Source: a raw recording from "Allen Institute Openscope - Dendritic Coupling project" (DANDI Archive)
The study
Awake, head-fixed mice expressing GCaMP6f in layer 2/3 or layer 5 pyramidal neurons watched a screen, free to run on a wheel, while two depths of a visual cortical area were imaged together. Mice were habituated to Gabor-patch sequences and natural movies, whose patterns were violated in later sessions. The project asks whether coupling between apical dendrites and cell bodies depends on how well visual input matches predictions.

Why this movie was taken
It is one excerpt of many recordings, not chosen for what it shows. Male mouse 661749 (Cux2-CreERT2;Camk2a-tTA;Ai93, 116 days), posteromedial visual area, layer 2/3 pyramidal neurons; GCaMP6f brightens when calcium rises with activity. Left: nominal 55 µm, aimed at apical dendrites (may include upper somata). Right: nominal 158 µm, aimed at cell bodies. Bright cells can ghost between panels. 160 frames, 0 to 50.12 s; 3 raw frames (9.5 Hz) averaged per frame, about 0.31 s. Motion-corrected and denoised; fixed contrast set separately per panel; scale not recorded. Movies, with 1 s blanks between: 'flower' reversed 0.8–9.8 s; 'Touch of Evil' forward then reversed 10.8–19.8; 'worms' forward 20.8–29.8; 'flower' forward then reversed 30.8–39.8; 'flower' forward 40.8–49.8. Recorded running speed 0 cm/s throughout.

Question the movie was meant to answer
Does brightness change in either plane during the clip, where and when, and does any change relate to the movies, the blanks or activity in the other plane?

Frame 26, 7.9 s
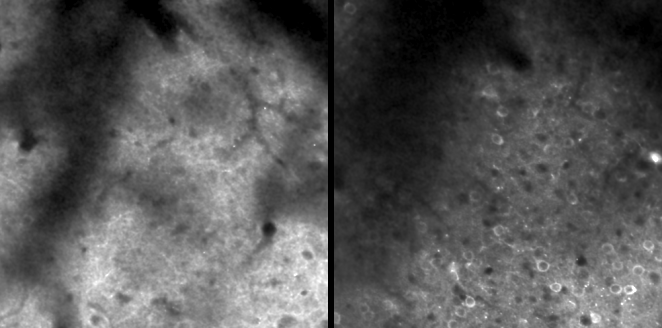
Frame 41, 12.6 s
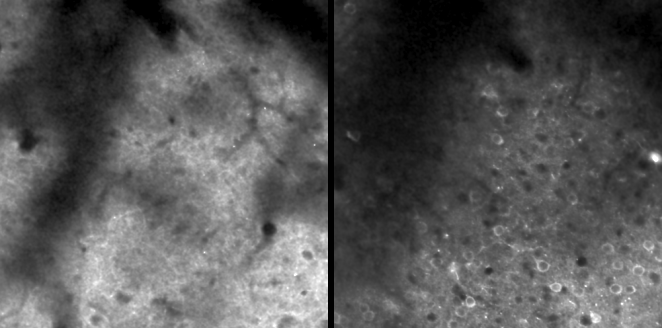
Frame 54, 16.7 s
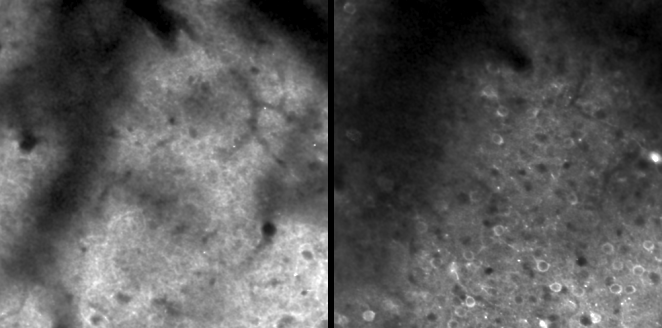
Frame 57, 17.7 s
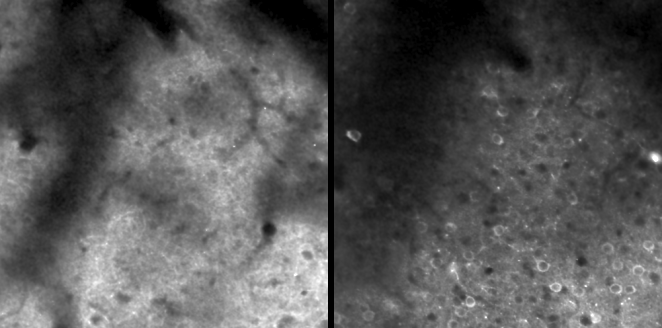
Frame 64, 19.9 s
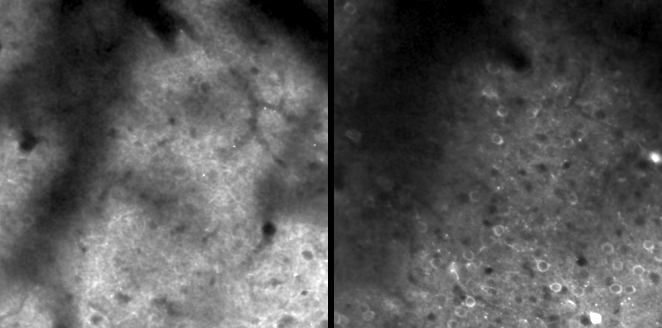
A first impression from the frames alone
A two-depth dendrite group fires once per 'flower' clip, and its double peak in the mixed clip may bracket the reversal. Seen: the group fires together at 3.5-4.4, 36.6-37.2 and 46.6-47.0 s, and not in the two other clips. The forward event comes about 5.8 s after onset. The reversed event comes about 2.7 s after onset, so both sit near the same point of a 9 s movie. The mixed clip also gives its event 5.8 s after onset, with two peaks 0.6 s apart. Inference: if that clip turned round at its midpoint (35.3 s), different content would be on screen at 36.6 s, so the notes' content reading would fail there. Either the turn came near 36.9 s and the feature was crossed twice, giving the double peak, or the cell fired when the expected forward feature was due. The second option bears directly on prediction. Only one event per clip exists here.

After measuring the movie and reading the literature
Six dendrite sites flip order with film direction
In one mouse, six small pieces of nerve-cell branch lit up together in each of three showings of a flower film, and the three that lit up first when the film ran forwards lit up last when it ran backwards, though each version was seen only once.

Two tests come first. When the mixed clip turned cannot be read from the record, and my one indirect test that leaves out these sites failed: late mixed activity resembles reversed activity at the offset a 6 s turn predicts, but p is 0.078, or 0.56 for the best offset, and the resemblance rests on one deep soma. There are also no repeats: each version of 'flower' was shown once.

The events are real. In a still mouse, six dendritic sites brighten by about 10-37% in each 'flower' clip (17 of 18 site-events above 5 MAD), and none of the six does so in 'Touch of Evil', 'worms' or the blanks. Drift, brightness changes and ghosting between planes do not explain them. Automatic segmentation is less clean: 6 of 8 ROIs active in all three windows are also active outside them.

Their order depends on playback. With masks drawn from another clip, the corner and two deep sites (B) come later than the rod, branched neurite and punctum (A) in 9 of 9 pairs in the reversed clip and 0 of 9 in the forward clip. Forward and reversed times sum to about 9.0-9.2 s. This is what content locking to two neighbouring moments would give. The limits are that the groups were set after looking, their correlations overlap, some sites are probably one neurite, and six independent sites would split this way by chance once in 20.

In the mixed clip, two of three B sites dip robustly at frame 118, where A peaks. A film crossing both moments and turning about 6 s in would do this; so might ordinary burst shape, since the corner has a flat top in the reversed clip. The reader's double peak is therefore confirmed, but its link to the turn is not. Firing on expectation is disfavoured by the mirror-timed reversed event, not excluded.

Could processing have made this? The panels are single planes, not projections. Averaging to 0.315 s limits the forward lag (0.16-0.25 s) to less than a frame, and denoising may shape fine dips, but neither, nor a fixed delay between planes, should flip order with playback. The excerpt is about 50 s of a session of over an hour, so it may be an unrepresentative trial.

Elsewhere evidence is mixed. In the same mouse on another day 3 of 3 usable ROIs reversed order, but in a second mouse most of 20 ROIs fired at the same elapsed time, and two identically labelled clips misaligned; a third showed no clear locking. The whole-population mirror test was not significant.

The nearest opened paper, PMC10619982, already shows movie-segment firing in AM-PM that tolerates scrambling. What is left is a single-trial order flip in six dendritic sites. It gives no evidence for a prediction signal.

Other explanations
1. Prediction: firing when the forward feature is due although the clip turned at 4.5 s. For: mixed and forward times agree, and the turn is unknown; no valid test here rules out a midpoint turn. Against: it does not account for the mirror-timed event in the reversed clip or for B-A-B. About 0.1.
2. Chance coincidence of spontaneous events. For: single trials. Against: 4 of 235 ROIs (3 in A, 1 in B, two probably one neurite) meet a mirror criterion against a mean of 0.12 under segment shifts, p about 0.003, criterion chosen afterwards. About 0.1.
3. Spiking or bursting shape explains the double peak, with no link to the turn (compatible with content locking). For: flat-topped reversed response; only 2 of 3 B sites robust. Against: the dip coincides with A's peak. About 0.3.
4. Film-evoked arousal or eye movement: running was 0, but pupil and eyes are unavailable. Untested; could contribute. About 0.1.
5. Imaging artefact. Against: checks. A plane-to-plane sampling delay is fixed, so it cannot flip sign, and the shallow corner flips with the deep sites. About 0.02.

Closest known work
Nearest: PMC10619982 (opened at search words): movie-fields in nearly all visual-area neurons, including AM-PM; visual-cortical selectivity largely survives scrambling. Same: firing tied to movie segments in PM-type areas despite changed order. Differs: electrophysiology, scrambling not reversal.
PMC8397750 (opened at search words): V1 L2/3 sparse episodes precise in movie time. Differs: V1; no reversed film in the passages read.
PMC6974354 (opened at search words): L5 tuft, trunk and soma calcium strongly correlated. Differs: L5, V1, gratings.
PMC10860604 (opened at search words): dendritic and somatic responses to violations, not the same neurons.
PMC10849505 (opened at search words): V1 L2/3 activity when an omitted stimulus was due, the basis of rival 1.
Left as new: only a single-trial order flip of six dendritic sites under reversed playback. No paper on this turned up.

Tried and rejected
Independent late-turn test with target areas removed: looked supportive, failed its null and rests on one soma.
Separating A and B by correlation: ranges overlap; my first draft said otherwise.
Finding the same dendrites in two same-mouse movies: best match 0.28-0.54 and slow, against about 0.7-0.95 in the main movie.
Fitting the turn from mixed-versus-forward similarity: flat beyond about 5.5-6 s.
Whole-population mirror test: not significant in the main movie, negative in rec_15984104.
Self-palindrome scan: weak maximum near 5.5-5.75 s, about zero correlation.
Raw pixel similarity: dominated by slow drift.

